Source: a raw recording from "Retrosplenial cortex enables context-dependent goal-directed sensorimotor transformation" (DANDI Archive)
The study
Thirsty head-fixed mice lick for water after a brief single-whisker deflection, rewarded only under one of two background noises; licking after a tone is always rewarded. The authors ask how context changes the flow of cortical activity from sensation to movement.

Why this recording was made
It is one of many sessions combining widefield imaging with a blue laser aimed at one site per trial, to excite inhibitory neurons (VGAT-ChR2, inferred). Left dorsal cortex is imaged through the skull; jRGECO1a is brighter with more population calcium. One dF/F panel, -3.5% (black) to +10.8% (white); anterior right, lateral up, midline at bottom. Pixels before 2x enlargement 27.8 µm; five raw frames averaged, 0.1 s per frame. Four 5 s trials are joined, so the picture jumps at 5, 10 and 15 s. Pink noise, whisker not rewarded; no lick response recorded. No-stimulus trials at 1, 6 and 16 s; whisker deflection at 11 s. Laser 1-2, 6-7 and 11-12 s at a control site just off the left edge; 16-17 s at x 38%, y 46%, near whisker S1 (36,42). Limits: no single cells, no haemodynamic, motion or bleaching correction; laser light can cause a bright artefact; the top right is outside the brain; other movements are unlisted.

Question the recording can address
Does cortical fluorescence change around the whisker deflection or laser periods, where and when, and how does it vary otherwise?

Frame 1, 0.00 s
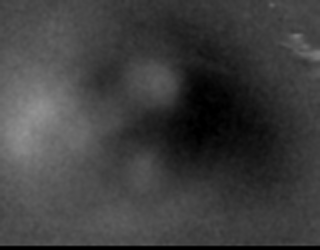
The dorsal cortex of this awake, thirsty mouse is already unevenly active before any laser or stimulus. jRGECO1a calcium is relatively high across posterior cortex, probably including visual and parietal areas, and low across a broad territory anterior to whisker S1, probably sensorimotor and frontal cortex. Two weaker active islands border that trough, one anterolateral to whisker S1 and one nearer the midline. Such patchwork fits ongoing spontaneous or movement-related activity, but it is a single moment, and uncorrected blood-volume changes could contribute.

Each pixel pools calcium from many cell bodies and neuropil. Normally, a whisker deflection travels through brainstem and thalamus to whisker S1, then spreads to secondary somatosensory and motor areas; in trained mice, frontal and tongue-jaw motor cortex can turn that signal into licking. Here pink noise marks the context in which whisker touch earns no water, so sensation should be uncoupled from licking.

The laser is presumed to drive ChR2 in GABAergic neurons, which would silence nearby pyramidal cells and reduce their output. The trials compare a control site outside the view, without and with whisker deflection, with a site near whisker S1. This opening state shows how large the background is against which any evoked change must be judged.

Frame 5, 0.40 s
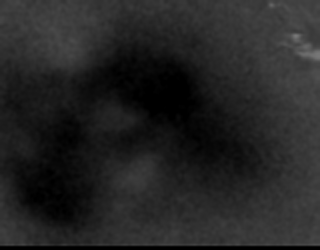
Cortical activity reorganises within a few tenths of a second, with neither whisker deflection nor laser yet delivered. Posterior cortex, probably visual and parietal, stays active through 0.2 s, then its calcium signal collapses, and by 0.4 s its medial part is among the quietest tissue in view. Shared excitatory drive there has probably dropped.

At 0.2 s whisker S1 briefly lights up as a compact focus that was absent a frame earlier, and fades over the next two frames. A self-generated whisker movement or a spontaneous thalamocortical burst could produce this; whisking is not recorded here, so the cause is open. The island anterolateral to S1 also falls silent, while the one nearer the midline dims and then returns.

Blood-volume changes usually unfold over about a second, so shifts this quick and local are more likely mostly neural, although motion is uncorrected. A single brief S1 flash therefore cannot by itself be taken as a whisker-evoked response.

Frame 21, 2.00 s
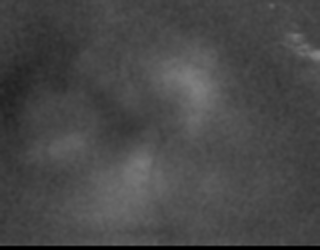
Posterior cortex, probably visual and parietal, falls below its usual level for as long as the control laser is on, after a different, spontaneous silence has swept sensorimotor cortex. At 0.5 s, with no light, calcium reaches the display floor from whisker S1 through tongue-jaw cortex while posterior cortex recovers. That silence shrinks toward S1 by 0.9 s, and tongue-jaw areas are active by 1.2 s.

As the laser starts, posterior cortex dims; by 1.1 s nearly all the posterior half of the view, S1 included, is deeply quiet. Much of this broad loss eases within 0.1 s, but the posterior edge, the tissue nearest the off-view site, stays 1-3% below its low-activity baseline until 2.0 s. Light spreading from that site could excite GABAergic neurons there and withdraw excitation from neighbours, although one trial cannot exclude coincidence.

Anterolateral foci at 1.3, 1.5 and 1.9 s, near tongue-jaw S1, show that the rest of cortex is not silenced. The deepest spot wanders, medially at 1.5 s and back to the posterior edge by 1.8 s, so spontaneous swings ride on the laser-period loss.

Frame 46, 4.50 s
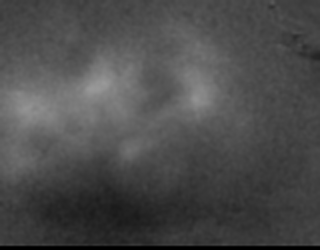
Posterior cortex is released from its quiet within about 0.2 s of the control laser ending, then climbs to a much later peak. By 2.1-2.2 s the posterior edge is about 2% above its low-activity baseline, and cortex medial to whisker S1 and anterolateral cortex are co-active. The timing fits the end of inhibition, perhaps with rebound firing, which follows optogenetic silencing in other work [PMC6892606], though one trial leaves coincidence open. Posterior cortex, probably visual, then builds a focus by 3.2 s, peaks at 3.5 s near 6% and is weaker but still active at 4.5 s. A peak 1.5 s after offset is late for rebound; spontaneous activation, arousal or a slow blood-volume contribution fit better.

Sensorimotor cortex switches faster: activity anterolateral to S1 is strong at 3.2 s, fades by 3.7 s, reappears farther anterior, near tongue-jaw S1, at 4.0-4.1 s, and by 4.5 s stands beside a second focus just posterolateral to S1. Posteromedial cortex, probably retrosplenial, dips at 2.4, 3.4 and 4.5 s and recovers between. Self-movement could engage these areas; reversed contrast at the off-brain edge hints at slight motion.

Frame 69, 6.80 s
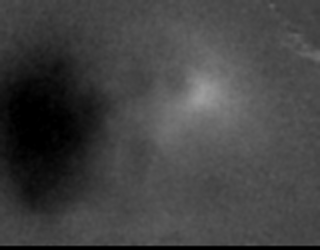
Posterior cortex, probably visual and neighbouring parietal areas, falls quiet as the second trial's control laser starts and stays quiet while it is on, though no whisker stimulus is given. It is modestly active through 5.9 s. Posterolateral cortex darkens by 6.1 s, the loss spreads by 6.3 s, and by 6.8 s nearly 2 mm² lies deeply below baseline, centred about half a millimetre inside the edge nearest the off-view site. The same tissue was held down during the first control laser, so a laser effect is now likely. Direct GABAergic inhibition by spreading light and lost excitatory input could both contribute, since photoinhibition is known to reach beyond the light by about 1 mm [PMC6892606]; light seen by the mouse is another possibility. A broad dip at 4.8 s, without light, is over within 0.2 s, so duration separates the two better than depth.

Sensorimotor cortex is active before the laser as a band from medial to whisker S1 toward anterolateral cortex. During it, activity concentrates near tongue-jaw S1 and peaks at 6.7 s, perhaps with an orofacial movement or released from posterior influence.

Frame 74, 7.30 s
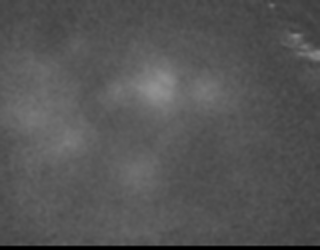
Posterior cortex, probably visual and parietal, stays suppressed until the control laser ends at 7.0 s and is released within about 0.3 s. Only its medial part brightens early, at 6.9 s, as it also did between dips during the laser. Tissue at the posterior edge, nearest the off-view site, is still about 2% below baseline at 7.0 s, half recovered at 7.1 s, above baseline by 7.2 s and clearly active at 7.3 s. Inhibition ending at light-off would give this order; the first trial's release was equally prompt. The lag fits jRGECO1a kinetics and the time excitation needs to rebuild, and it is too short for blood volume to be the main cause.

Sensorimotor activity meanwhile changes territory. The anterolateral focus fades as a band links it to cortex medial to whisker S1, perhaps limb or trunk areas, which peaks near 7.0 s. A second focus then grows just anterolateral to S1, in tissue that was quiet at 6.9 s, while the medial patch declines. This could be a wave or sequential recruitment during an unrecorded movement; the frames cannot separate these.

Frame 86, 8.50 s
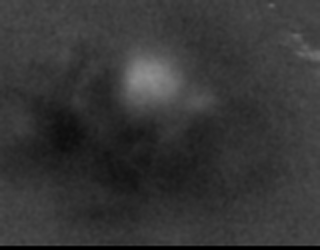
Posterior cortex, probably visual and parietal, goes through a burst and collapse of its own after the control laser has ended. It strengthens by 7.5 s, stays strongly active through 8.3 s with a brief dip at 8.1 s, and has weakened by 8.4 s; by 8.5 s its medial part and cortex medial to whisker S1 are deeply quiet. This fall takes about 0.2 s and comes 1.5 s after laser offset, so withdrawal of shared excitatory drive is the simplest cause. Unlike the second-long loss during the laser, which held the posterior edge far lower, this collapse barely takes that edge below baseline.

The sensorimotor focus just anterolateral to S1 is extinguished by 7.5 s, leaving a quiet patch with an active anteromedial rim, perhaps through local inhibition or adaptation after the burst. Activity builds farther anterior, near tongue-jaw S1, by 7.8-7.9 s, nearly fades at 8.1 s, then returns near the former focus. Cortex medial to S1 dips once already at 8.2 s. Both posterior and sensorimotor cortex were active at 7.9 and 8.3 s, so they are not strictly antagonistic.

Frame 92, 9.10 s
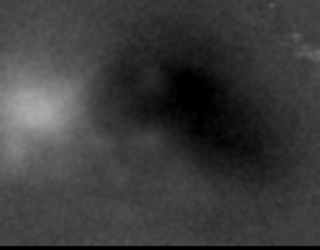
The balance of activity reverses: sensorimotor cortex falls silent while posterior cortex, probably visual, activates, about 2 s after the control laser ended and with no whisker stimulus. The focus anterolateral to whisker S1 peaks at 8.6 s, then weakens at 8.7 s as S1 and a patch anteromedial to it become briefly active. It flares again slightly farther anterior at 8.8 s, then collapses. By 9.1 s a deeply quiet band runs from there toward anteromedial, probably motor, cortex and reaches the display floor. Such broad loss within 0.3 s suggests withdrawal of shared excitatory drive, perhaps as an unrecorded movement ends, although recruited inhibition is possible.

Posterior calcium begins rising by 8.7 s, before that collapse, and consolidates into a strong focus by 9.1 s. Silencing of sensorimotor cortex therefore did not start it; a state change could drive both. A weaker posterolateral patch fades meanwhile. This large unstimulated swing strengthens the case that quieting alone is not a laser signature.

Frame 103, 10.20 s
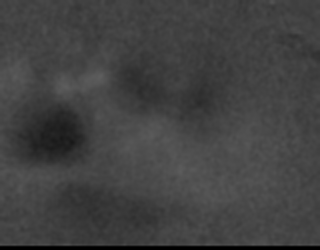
Posterior cortex, probably visual, holds its high-calcium focus until 9.6 s and has weakened by 9.8 s, so the posterior state outlasts the sensorimotor collapse. Sensorimotor silence lifts piecemeal: at 9.5 s a compact patch anterolateral to whisker S1 fires, then largely fades within 0.1 s, and by 9.8 s the tissue around it is quiet again while a more medial patch is active. Brief local drive, perhaps from self-movement, followed by inhibition or adaptation would fit.

At 10 s a separate trial begins, so the different pattern there is not a continuation. Posterior cortex, a patch near S1 and a posteromedial strip, probably retrosplenial, start active. By 10.2 s the strip is quiet and a focal posterior area, perhaps visual-parietal, is deeply so, resembling the 0.4 s collapse. With laser and whisker deflection still 0.8 s away, neither can cause this; shared excitatory drive has probably dropped. The coming whisker deflection will therefore meet a cortex already in flux.

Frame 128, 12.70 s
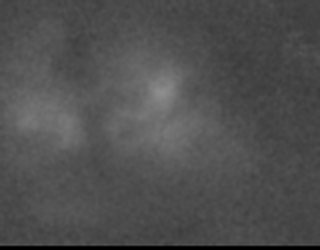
Whisker S1 and S2 may give a weak, brief response to the deflection; sensorimotor cortex activates strongly only later, and posterior cortex is again held down by the control laser. Before the stimulus, posterior cortex is active and S1 lies in a quiet pocket. Within the first 0.1 s after 11.0 s, a narrow strip along posterior S1 and S2 brightens by about 1.5% while cortex overall dims; frontal cortex near whisker M1/M2 follows at 11.1 s, and S1 has faded by 11.2 s. This order fits the known sensory-to-frontal spread, but spontaneous S1 swings have been larger and the laser starts together with the whisker.

Sensorimotor cortex stirs from about 11.5 s, peaks near tongue-jaw S1 at 12.3 s, and shrinks to a focus nearer S1 by 12.7 s. A similar rise came during the second trial's laser with no whisker stimulus, so it is not specific to touch; delayed recurrent drive or unrecorded movement could explain it, and no lick was recorded.

Posterolateral cortex falls below baseline by 11.1 s, is deepest at 11.8-12.0 s and recovers by 12.2 s. This third repeat beside the laser site makes a laser effect likely.

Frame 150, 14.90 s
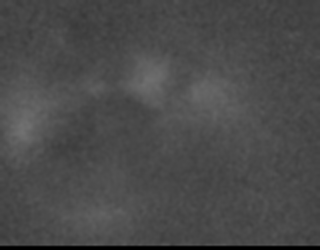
Posterior cortex, probably visual, stays active while sensorimotor cortex alternates between firing and silence, 2-4 s after the whisker deflection and too late for a direct sensory response. The posterior focus is strong at 13.1 s, weaker at 13.4-13.6 s, peaks at 14.3 s and declines by 14.9 s. Sustained arousal or visual drive could hold it; rebound after the nearby control laser is possible, but the variable timing of posterior peaks across the three trials argues against a fixed aftereffect.

Tissue anterolateral to whisker S1 bursts at 12.9 s. At 13.4 s cortex anteromedial to S1 dips below baseline as a focus lights up just posterolateral to S1; by 13.6-13.8 s the anteromedial tissue is active and the silence lies anterolaterally and frontally. Activity then returns as a ring around a quieter pocket at 14.2 s and fills it at 14.4 s, the strongest sensorimotor burst of these seconds. It collapses within 0.2 s, the pocket is quiet again by 14.6-14.7 s, and only weak foci stand at 14.9 s. Such reversals suggest excitation followed by recruited inhibition or adaptation, perhaps during movement, since edge contrast outside the brain at 14.2 s hints at motion.

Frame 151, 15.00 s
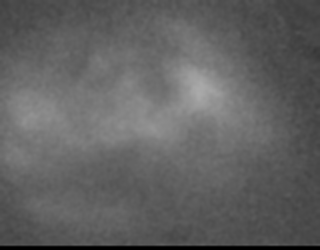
A new trial starts here, so the contrast with 14.9 s is a jump between trials and not a burst within 0.1 s. This mouse's cortex now begins broadly active: raised calcium runs from posterior cortex, probably visual, through whisker S1 and the tissue medial to it, to a stronger focus anterolateral to S1, perhaps orofacial or forelimb sensorimotor cortex. A quieter pocket separates S1 from that focus, and medial cortex is less active. Such joint engagement fits heightened arousal or movement, probably through shared thalamic and neuromodulatory drive, though blood volume or the choice of dF/F baseline could lift the whole level.

Posterior and sensorimotor cortex are again active together, as at 7.9 s, so their opposition is only occasional. The laser site near S1 lies in this active tissue, so inhibition there would have activity to remove. Illumination is still 1 s away, however, and spontaneous collapse could come first.

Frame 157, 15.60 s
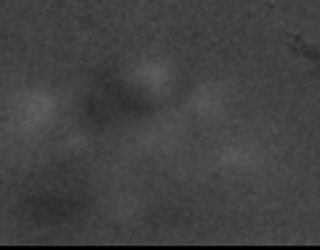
The mouse's cortex drops out of its broadly active state before the laser, probably because shared thalamic or neuromodulatory drive falls. jRGECO1a is still high in posterior and sensorimotor cortex at 15.1 s but dims widely by 15.3 s, too fast for blood volume to be the main cause.

Activity then switches territory. The strong anterolateral focus has gone by 15.3 s, while tissue in or beside the formerly quiet pocket between it and whisker S1 lights up and peaks at 15.4 s. Weaker patches then appear near the old focus and in anteromedial, probably frontal motor, cortex, and all three fade by 15.6 s. Linked recruitment during a small movement is plausible, since off-brain edge contrast hints at motion.

Whisker S1 and neighbouring tissue darken from 15.4 s and lie below baseline by 15.6 s, as does posteromedial cortex. This updates my 15.0 s note: the laser may now meet silence near S1, so darkness there could not by itself be credited to inhibition.

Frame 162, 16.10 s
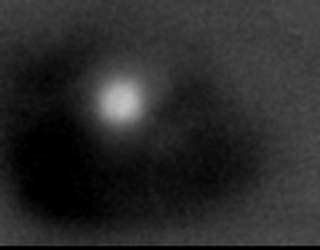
Light reaching cortex near whisker S1 coincides with silencing of much of the imaged hemisphere. Before it, a focus just anterolateral to S1 strengthens through 15.8-15.9 s and S1 recovers above baseline, so the silence I anticipated at 15.6 s had lifted. As the laser begins at 16.0 s, posterior and medial cortex dim; by 16.1 s calcium is more than 2% below baseline over about 4.5 mm², the posteromedial part reaches the display floor, a weaker loss extends toward anteromedial motor cortex, and the anterolateral focus has faded.

Blue light probably drives VGAT-ChR2 neurons, whose GABA silences local pyramidal cells. Loss more than 1 mm away probably adds withdrawn excitation, since photoinhibition spreads beyond the light through cortical coupling [PMC6892606]. The speed argues against blood volume as the main cause. A comparably broad loss came 0.1 s after the first control laser started, so the far part may not be specific to a site near S1; light seen by the mouse or a coincident spontaneous drop remain possible.

The round bright spot at the site cannot be read as excitation: blue-induced jRGECO1a brightening, known for this indicator [PMC4846379], or laser light probably dominates, hiding local inhibition.

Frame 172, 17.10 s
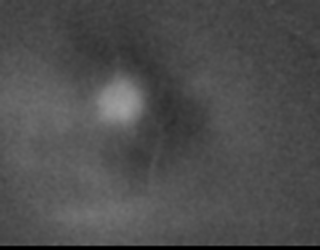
Silencing becomes tied to the laser site, then lifts quickly once the light ends. The broad loss at 16.1 s is partly relieved posteromedially by 16.3 s, partly returns at 16.4 s, and by 16.6-16.9 s tissue encircling the site near whisker S1 holds the deepest loss, including cortex just anterior to it. Sustained GABA release from ChR2-driven neurons would fit this persistent ring, so the far posteromedial loss that I linked to the laser at 16.1 s may have been partly a coincident spontaneous drop or a transient network effect.

By 17.1 s, just after offset, posterior and medial cortex rise above baseline while a weaker quiet arc remains anterior, lateral and medial to the site. Rebound firing, known after optogenetic inhibition, is plausible, though one trial cannot exclude spontaneous activation; slow blood-volume change may add to the lingering arc, where a fine vessel-like line is visible. The site's glow fades but outlasts the stated offset, which favours blue-induced jRGECO1a brightening unless the light ramps down.

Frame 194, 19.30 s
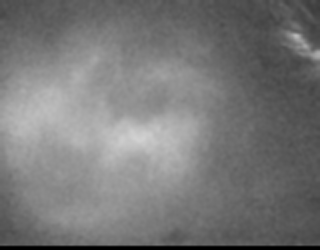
Cortex near whisker S1 recovers after the laser, then rejoins large spontaneous-looking swings. The glow has gone by 17.4-17.5 s, exposing a slightly quiet patch at the site, perhaps residual inhibition, while sensorimotor cortex anterolateral to S1 is already active. That patch has recovered by 17.8 s, as activity peaks medial to S1.

S1 falls below baseline again by 18.5 s and posterior and medial cortex join it at 18.6 s. Medial tissue recovers by 18.7 s, while S1 and posterior cortex stay mildly below baseline until about 19.0 s; the anterolateral focus dips at 18.8 s and returns. At 19.3 s most of posterior and central cortex is strongly active, especially medial to S1. Arousal or movement could drive this, and bright off-brain contrast hints at motion. More than 2 s after offset, it is late for simple rebound.

A branching vessel pattern brightens to a maximum near 18.4 s and has nearly gone by 19.3 s, strengthening the case for a blood-related contribution. Interneuron stimulation is known to dilate and then constrict arterioles [PMC4933561]; constriction or a change in blood oxygenation could reduce absorption, but tissue displacement could also reveal vessels.

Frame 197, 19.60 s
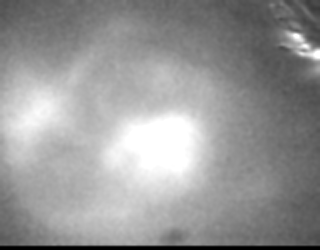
Cortex anteromedial to whisker S1, probably limb or trunk sensorimotor cortex, erupts into the strongest activity seen in the brain outside the laser spot. A streak strengthens at 19.4 s, then within 0.1 s the focus expands mainly anteriorly and medially and passes the display ceiling, where it stays through 19.6 s, so its true peak is hidden. Recurrent excitation joined by thalamic or movement-related input would fit this abrupt recruitment. Posterior cortex, probably visual, intensifies in parallel and contracts to a compact focus, while whisker S1 and anterolateral cortex rise only moderately.

This refines my 19.3 s picture: strong local activation now rides on a broad, shared rise. Contrast outside the brain sharpens together with it, supporting a body movement with arousal, though behaviour is not recorded. Tissue displacement alone poorly explains a large, smooth focus, and the jump is too fast for blood volume. At 2.5 s after laser offset, simple rebound remains unlikely.

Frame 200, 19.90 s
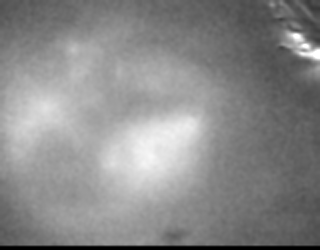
The sensorimotor burst ends: cortex anteromedial to whisker S1 stays above the display ceiling through 19.7 s, shrinks by 19.8 s and drops just below the ceiling by 19.9 s, while still well above its surroundings. Firing has probably declined through adaptation, recruited inhibition or loss of movement-related input. jRGECO1a decays over hundreds of milliseconds, so spiking may have fallen earlier than the calcium suggests.

The posterior focus, probably visual, dims more gradually, and tissue between the burst and S1 becomes slightly quieter. A weak patch strengthens posterolateral to S1, so the decline is not uniform. Off-brain contrast stays strong while the burst fades, which further argues that displacement did not create it, though a sustained posture change remains possible.

Across these four trials, ongoing swings rival or exceed evoked changes. The most convincing laser-linked effects are the quiet ring around the site near S1 and the posterior loss held through each control laser and released just after it. The single whisker deflection produced at most a weak, brief rise in S1 and S2 at 11.0-11.1 s.

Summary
Dorsal cortex in this awake mouse switches within tenths of a second between patterns of population activity, which jRGECO1a reports as pooled calcium. Shared thalamic, cortical and neuromodulatory drive probably raises or withdraws excitation over large territories, while recurrent excitation and inhibition shape local foci. Without light, collapses are mostly brief at the posterior edge (0.4, 8.5, 10.1 s) or sensorimotor (0.5, 9.1 s). Posterior cortex, probably visual and parietal, is instead held low for about a second during each control laser (1-2, 6-7, 11-12 s), recovers within about 0.3 s of offset, and later peaks near 3.5, 7.8 and 14.3 s. After the whisker deflection at 11 s, S1 and S2 rise by about 1.5% for 0.1-0.2 s; a larger sensorimotor rise peaks at 12.3 s. When the laser reaches cortex near S1, much of the hemisphere dims by 16.1 s; the loss then concentrates 0.6-1.2 mm around the site and lifts at 17.1 s. Cortex anteromedial to S1 produces the strongest burst, from 19.5 s, waning by 19.9 s.

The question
The movie answers partly. Fluorescence clearly changes with both laser positions. Near S1, broad loss at 16.1 s becomes a ring at 16.6-16.9 s, consistent with GABAergic inhibition; the glow at the site hides local activity. The control site, just off the posterior edge, is not without effect: the edge lies below baseline almost throughout all three control periods but in only about 9% of frames otherwise. The whisker response is at most weak: the joint S1 and S2 rise at 11.0 s, with frontal cortex following at 11.1 s, is unusual, but it is one trial, laser onset coincides, and S1 alone swings as much spontaneously. The 11.9-12.3 s rise is late and resembles one without whisker stimulus (6.7 s). Spontaneous swings are as large as or larger than evoked ones (9.1, 19.5-19.9 s). Context cannot be tested, since all trials had pink noise.

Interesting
1. The control laser suppresses nearby posterior cortex (1-2, 6-7, 11-12 s). Light may spread into visual cortex and drive inhibitory neurons there, or the mouse may see it. Weaker dips with release at offset appear in control trials of two other jRGECO1a mice, but not in the no-stimulus control trial of a calcium-insensitive mouse. Confidence is high for the timing and moderate for the inhibition. Masking light, lower power and ChR2-negative jRGECO1a mice would test it.

2. Tissue far from the S1 laser site dims at 16.1 s, yet its loss is partly relieved by 16.2-16.3 s, while the ring near the site is deepest later. A similarly broad, brief loss follows the first control laser's onset (1.1 s). Remote areas may lose excitation briefly and recover through other inputs, or respond to seeing light. Confidence is low, because spontaneous drops may coincide. Repeated trials and distant electrode recordings would separate these.

3. A burst anteromedial to S1 coincides with a posterior rise and sharper off-brain contrast (19.5-19.9 s). It may accompany limb or trunk movement with arousal. Central cortex of the calcium-insensitive mouse varies by only about 2%, against more than 10% here, so confidence is moderate that it is largely neural and low that it is movement. Limb video, pupil tracking and a calcium-insensitive reference channel would test this.

